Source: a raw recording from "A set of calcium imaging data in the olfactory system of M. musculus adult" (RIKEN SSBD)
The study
The authors use in vivo two-photon GCaMP imaging of sensory neurons and of mitral/tufted (M/T) cells, comparing activity during nasal airflow (natural breathing, artificial sniffing or continuous flow) and during odors.

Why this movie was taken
It is one of a series of short scans of the dorsal olfactory bulb in an anesthetized mouse, recording ongoing activity of M/T cell dendrites in glomeruli with GCaMP3 (brighter when calcium rises). No odor is listed; sniff times and airflow condition are unknown. Both panels show the same 509 x 56 µm strip, 0.66 µm per pixel, enlarged 3x. Top: fluorescence in gray, fixed contrast, lightly smoothed. Bottom: dF/F against the whole-movie mean, 5 µm blur: black no change, red +12%, yellow +32%, white +60% or more, blue -10%, cyan -20%. There are 120 frames, 0.061 s apart, 0.0 to 7.3 s from recording start. The baseline is the movie's own mean, not a rest period, and detector offset is not subtracted, so percentages are not absolute. Motion and bleaching are uncorrected and can also produce colour. No glomerulus is labelled.

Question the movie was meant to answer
Does M/T dendrite calcium change over time without a listed odor, and if so, where and with what timing?

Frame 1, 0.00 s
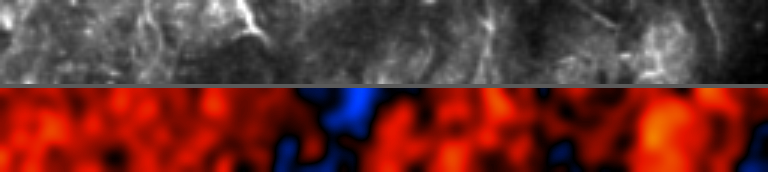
The strip crosses the input layer of the dorsal olfactory bulb, where mitral and tufted cells each send a primary dendrite into a glomerulus and branch there into a tuft. Sensory axons expressing the same odorant receptor converge on that glomerulus and release glutamate onto the tuft, while local interneurons restrain both sides. Depolarization and spikes that invade the tuft let calcium in, and GCaMP3 brightens; its response lasts several hundred milliseconds, so it blurs individual spikes. In other work, many sensory neurons also respond to air pressure, so airflow alone can drive this circuit. The test here is whether the tufts fluctuate without a listed odor, and whether they do so together or separately.

Fine dendritic mesh fills patches that are probably glomerular neuropil, crossed by brighter processes that may be dendrite trunks. At the start, most of this neuropil sits above its movie mean, and a compact, rounded tuft near one end is highest, at about 15% on average and 20% at its core. A dim zone between patches is close to or slightly below its mean, though low signal makes that value unreliable. The recording may have caught M/T dendrites during shared excitation, but early frames before bleaching would also look raised. A later fall and renewed rise would favour activity.

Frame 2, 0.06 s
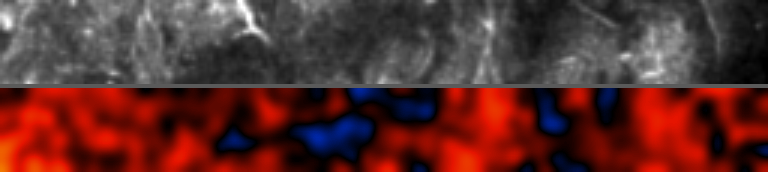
Some M/T tufts start to lose calcium while others hold, although 61 ms is too short to be sure. Averaged over its whole territory, the compact, rounded tuft slips from about 15% to 10% above its movie mean, and neuropil beside the bright branching process slips from about 8% to 4%. Neuropil at the opposite end and around the upright processes nearer mid-strip stays at about 9%. In purified GCaMP3 at body temperature, fluorescence halves about 0.13 s after calcium is removed [PMC4630588], so falls of this size fit glutamate drive that has just waned.

The small patches that rearrange inside these territories, especially in the dim zone, are more likely photon noise. That noise averages out to about 1% across a whole patch, so it does not easily explain the two territory-wide falls. Bleaching would not favour two patches over their neighbours, but both bleaching and shared calcium still fit the elevation that remains.

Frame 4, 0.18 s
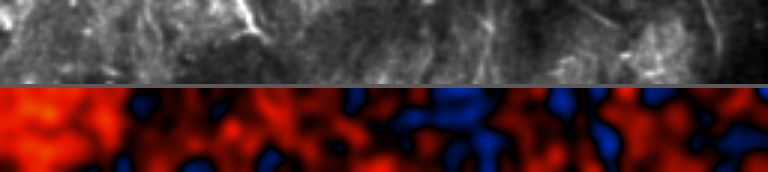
The M/T dendrites stop behaving as one group: neuropil at the end opposite the compact, rounded tuft holds at about 10% above its movie mean, and higher in small spots, while most of the rest sinks. The raised territory fills about 80 µm and ends rather abruptly, a scale that fits a glomerulus, so its tufts probably share sensory input that their neighbours lack. The compact tuft continues the fall begun in the last step, reaching about 3% at 0.12 s and staying low, so that first drop was real.

Neuropil around the upright processes nearer mid-strip goes from about 9% above its mean to 1% below within 0.12 s, which GCaMP3 can follow at body temperature. The dim neuropil farther along gains about 4% over the same steps, so the territories are not moving as one. Uniform bleaching would not spare one end or raise another, which favours separate glomerular activity, although local focus drift remains possible. A single divergence cannot yet establish a rhythm.

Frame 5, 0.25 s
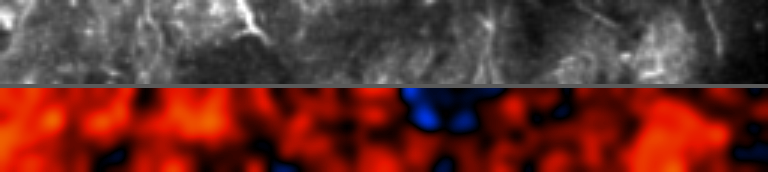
The M/T tufts brighten again across several separate patches, so the elevation near one end no longer stands alone. That end stays about 10% above its movie mean, while neuropil beside the bright branching process climbs from about 3% to 13%, with spots near 20%. The compact, rounded tuft at the opposite end strengthens as quickly, from about 5% to 13%. GCaMP3 can begin rising within one 61 ms step, so glutamate release from sensory axons may be depolarizing several glomeruli almost together; shared airflow drive is possible, but no sniff time is available to test it.

Bleaching cannot produce this renewed rise, and part of the dim zone between patches stays slightly below its mean, which argues against a uniform brightness change. Focus movement remains possible until the rise persists. The elevation now continues well past the abrupt 80 µm edge, weakening the earlier idea that this edge marked a glomerulus with input its neighbours lacked; those neighbours may simply have lagged.

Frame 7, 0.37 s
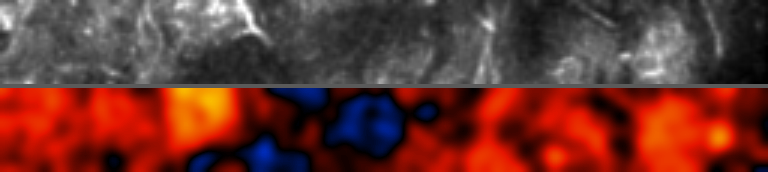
The M/T tufts beside the bright branching process keep gaining calcium, climbing from about 13% to nearly 19% above their movie mean and close to 28% at the core, though the second step adds little. The rise fills a patch of bright neuropil about 45-50 µm across and stops at its border with the darker tissue, so these tufts probably share one glomerulus and its sensory input. Persistence and this anatomical fit make photon noise unlikely, though a focus shift could still contribute.

The compact, rounded tuft also rises, to about 18% at 0.31 s, then eases to 14% while the first patch holds. A short stretch of the thin process flanking it reaches about 16%, so calcium probably rises in that single dendrite too.

Mid-strip neuropil instead falls, to a few percent below its mean at its lowest part, after reaching about 6% at 0.25 s. Local interneurons could be suppressing it, but input that arrives and ends slightly earlier would give the same result. This dip sits some 50 µm from the earlier one, which has recovered, so that zone was not the steady reference the last note took it for.

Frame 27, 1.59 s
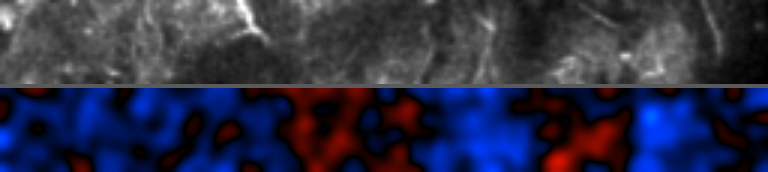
The M/T tufts now pulse, losing most of their shared calcium in steps. After the first peak, the compact, rounded tuft and the patch beside the branching process rise again together at about 0.61, 0.98-1.04 and 1.35 s, roughly 0.37 s apart. Each peak is no larger than the last: the patch goes from 19% above its movie mean to 11, 8 and 5%, and the tuft from 18% to 8, 8 and 6%. Between peaks the tuft falls as low as 10% below its mean, ending at about 7% below.

The interval matches breathing in anesthetized rodents, 2-4 Hz, which entrains sensory axons and M/T cells without odor [PMC7378796]. Sniff-driven input is therefore likely, but no breathing trace confirms it. The bright branching process keeps its sharpness and brightness while neighbouring neuropil pulses, so focus change is an unlikely cause.

Mid-strip neuropil peaks about one frame earlier, at 0.92 and 1.29 s, and is already raised while the compact tuft is low; earlier drive could explain this without release from inhibition. The far end sinks from about 10% to 5% below its mean by 0.86 s with little pulsing. Waning slow activity or bleaching could underlie that decline.

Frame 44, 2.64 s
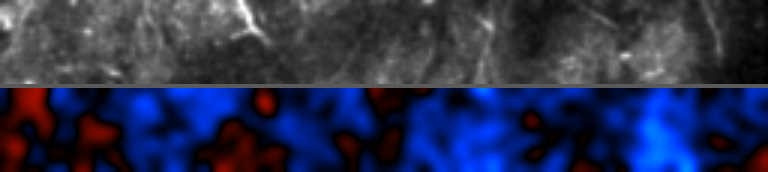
The M/T dendrites keep pulsing, and a separate slow calcium rise crosses the end opposite the compact, rounded tuft. Neuropil there climbs from about 3% above its movie mean at 2.27 s to 10% at 2.45 s, near 20% at its core, then returns to its mean by 2.64 s. The rise fills the same 80 µm or so as at 0.18 s. That recurrence revives the idea of a glomerulus with its own input, which I had discounted.

The compact tuft peaks at about 1.72, 2.02 and 2.45 s, only 4-7% above its mean, with troughs of 7-10% below. Mid-strip neuropil again comes first, reaching about 8% at 2.33 s, so its lead is a repeated feature and suggests earlier sensory drive or different inhibition. Neuropil between the dim zone and the compact tuft makes a slower rise, to 9% at 1.72 s.

At 2.45 s most of the strip is raised together; by 2.64 s most is below its mean. The compact tuft falls from 7% above to 10% below in 0.18 s, steep but within GCaMP3's reach if its resting fluorescence lies about 20% below the movie mean. Tissue movement is not needed to explain it, though it is not excluded.

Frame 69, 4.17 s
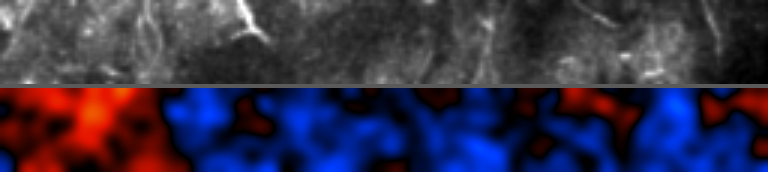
The M/T tufts of two territories show local calcium events on top of the pulsing. Neuropil beside the compact, rounded tuft, on the side toward the dim zone, brightens alone across about 50 µm: it starts at 2.76 s, averages 13% above its movie mean at 2.88 s and is back at its mean by 3.13 s. The compact tuft rises only briefly at 2.76 s and is falling while this neighbour peaks, so the two glomeruli probably receive different input.

The compact tuft keeps its 0.37 s rhythm, with peaks of 5-9% at 3.19, 3.56 and 3.92 s. Neuropil around the upright processes nearer mid-strip peaks at or just after it each time, at 6% by 3.98 s, so its place in the sequence recurs. The far end then climbs from just below its mean at 3.80 s to 8% at 4.11 s, over 20% at its core, and remains high at 4.17 s while the patch beside the branching process stays near or below its mean. Input specific to the far end would probably produce this, and its recurrence strengthens the case for activity. The rise now spans about 90 µm or slightly more, so it may cover more than the single glomerulus I proposed.

The compact tuft falls from 6% above its mean to 5% below between 3.98 and 4.11 s, as in earlier cycles and compatible with GCaMP3 decay.

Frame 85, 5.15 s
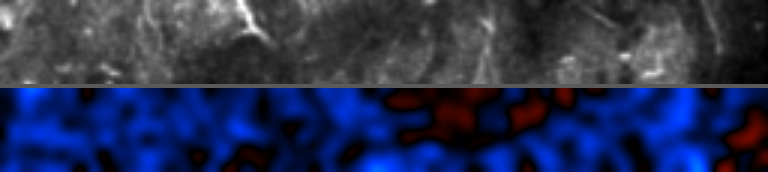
The M/T tufts at the far end lose their calcium while the pulsing continues elsewhere. That neuropil falls from about 8% above its movie mean at 4.11 s to 1% below by 4.41 s and stays low through 5.15 s, a rate that fits GCaMP3 decay as excitation wanes. The bright branching process stays in place, so this was probably a real, local calcium event. The strip of neuropil adjoining that end peaks later, at 8% by 4.29 s and in step with the compact, rounded tuft, so it probably belongs to a separate territory.

The compact tuft swings from about 7% above its mean at 4.29 and 4.66 s to 9-11% below in the troughs at 4.54 and 4.84 s, then reaches only 3% at 5.03 s. The neuropil around the upright processes again peaks with it or slightly later, at 4.72 and 5.03 s, by about 3-4% on average. The steady interval makes random noise a poor explanation for these reversals and favours a repeated, breath-rate drive.

At 5.15 s most of the strip is below its mean, but it was equally low at 4.54 s and recovered within two frames. This looks like a trough of the rhythm after a weak peak rather than a lasting quiet state; bleaching may add a slow component.

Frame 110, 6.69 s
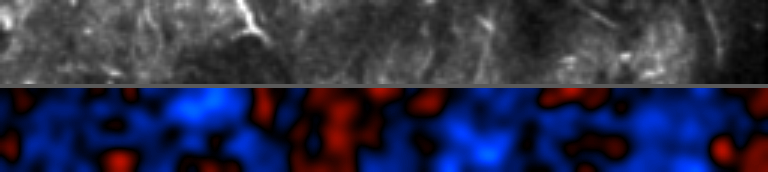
The M/T dendrites brighten again, now with two strong bouts in mid-strip, so bleaching cannot be the whole explanation for the low state at 5.15 s. Mid-strip neuropil reaches about 11% above its movie mean at 5.64 s across some 80 µm and 9% at 5.95-6.01 s, about one rhythm interval apart. Darker tissue below the branching process follows the first bout, at about 10% by 5.76 s. The far end stays mostly near its mean, so these territories probably do not share one fixed drive.

A compact profile at the mid-strip edge, roughly 10 µm across, brightens by 5.70 s, peaks near 30% at its centre at 5.95 s and fades by about 6.5 s. It could be a small cell body or a dendritic swelling; outlasting two pulses suggests its own calcium entry rather than the surrounding rhythm alone.

The compact, rounded tuft keeps its 0.37 s rhythm, with peaks of 6-7% at 5.33, 5.70 and 6.07 s, then rises from 8% below its mean at 6.32 s to 14% above at 6.44 s, about 20% at its core. This strongest pulse since the opening fills its 40-45 µm territory and stops near the border, as expected if one glomerulus's dendrites share input. It falls to about 2% by 6.56 s, within reach of GCaMP3 decay. The patch beside the branching process barely exceeds its mean, then sinks to about 8% below.

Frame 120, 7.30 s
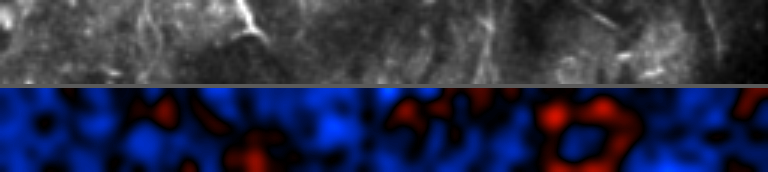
The M/T dendrites complete two more pulses, the first strongest around the upright processes and the second widespread. Neuropil around those processes averages 9% above its movie mean at 6.87 s, about 20% at its core, and stays near 8% at 6.93 s across some 60 µm while its neighbours are low, as separate glomerular input would produce. It peaks one frame after the compact, rounded tuft, which reaches 7% at 6.80 s, repeating their earlier order. By 7.05 s it is back at its mean, a fall compatible with GCaMP3 decay.

The compact tuft drops to 9% below its mean at 7.05 s and regains 7% above by 7.17 s, 0.37 s after its previous peak; the patch beside the branching process rises with it, and most of the strip is raised by 7.24 s. Shared sensory drive could start such a rise. The drop below the mean almost everywhere in the final frame is steep, near the limit for GCaMP3 in the compact tuft, so a small contribution from movement is possible.

The bright branching process nevertheless stays sharp and nearly constant through the pulses, which favours calcium over focus change as their main source. Without a breathing trace, coupling to sniffs remains an inference.

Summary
Sensory axons release glutamate onto M/T dendritic tufts inside glomeruli, while local interneurons limit the response. The resulting depolarization admits calcium and brightens GCaMP3. Two kinds of change are visible. First, most neuropil pulses about every 0.37 s, near 2.7 Hz, for about 20 cycles. The average swing is roughly 13% in the compact, rounded tuft, 10% beside the branching process, 8% around the upright processes, 7% in mid-strip and under 2% at the far end. Second, slower local events ride on top: the far end at 2.45 and 4.05-4.17 s, neuropil beside the compact tuft at 2.88 s, and a small profile at 5.7-6.4 s. Mid-strip also gives two strong pulses at 5.64 and 5.95-6.01 s.

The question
Yes, most probably. M/T fluorescence changes throughout without a listed odor, with reproducible timing and place. Mid-strip leads the compact tuft by about 75 ms and the upright processes lag it by about 45 ms, in every quarter of the recording. A single rigid movement would not give such lags. Sideways tissue shift stays within about 0.2 µm, and the bright branching process hardly changes while nearby neuropil pulses, so focus change is a poor explanation. The falls are near, but mostly within, GCaMP3's speed (half-time about 0.13 s at 37 °C [PMC4630588]). Three other scans of the series pulse at 2.7-2.9 Hz, also strongly in some neuropil and weakly in other parts. Breathing at 2-4 Hz entrains M/T cells without odor in anesthetized rodents [PMC7378796], so sniff drive is likely, but no breathing trace proves it. The raised start is less certain: the other scans also begin raised, and bleaching may contribute.

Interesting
1. Territories pulse at different, stable times. They may differ in receptor input, inhibition, or the mix of tufted and mitral dendrites, which prefer different sniff phases [PMC7378796]. Confidence is high for the timing, low for the cause. Record respiration and label tufted or mitral cells separately.

2. The far end and the neuropil beside the compact tuft show slow events with little rhythm. Their glomeruli may be weakly airflow-sensitive and driven by spontaneous or network activity. Confidence is moderate for calcium, low for the source. Map borders with labelled sensory axons, then block nasal airflow while breathing continues through a tracheal tube.

3. Pulse height varies: in the compact tuft, peaks near 0.3 and 6.4 s are strong, those near 1.7 and 5.0 s weak. Sensory drive or inhibition could change from breath to breath. The variation is clear, its origin uncertain. Vary airflow pressure in odor-free air, then block GABA receptors.

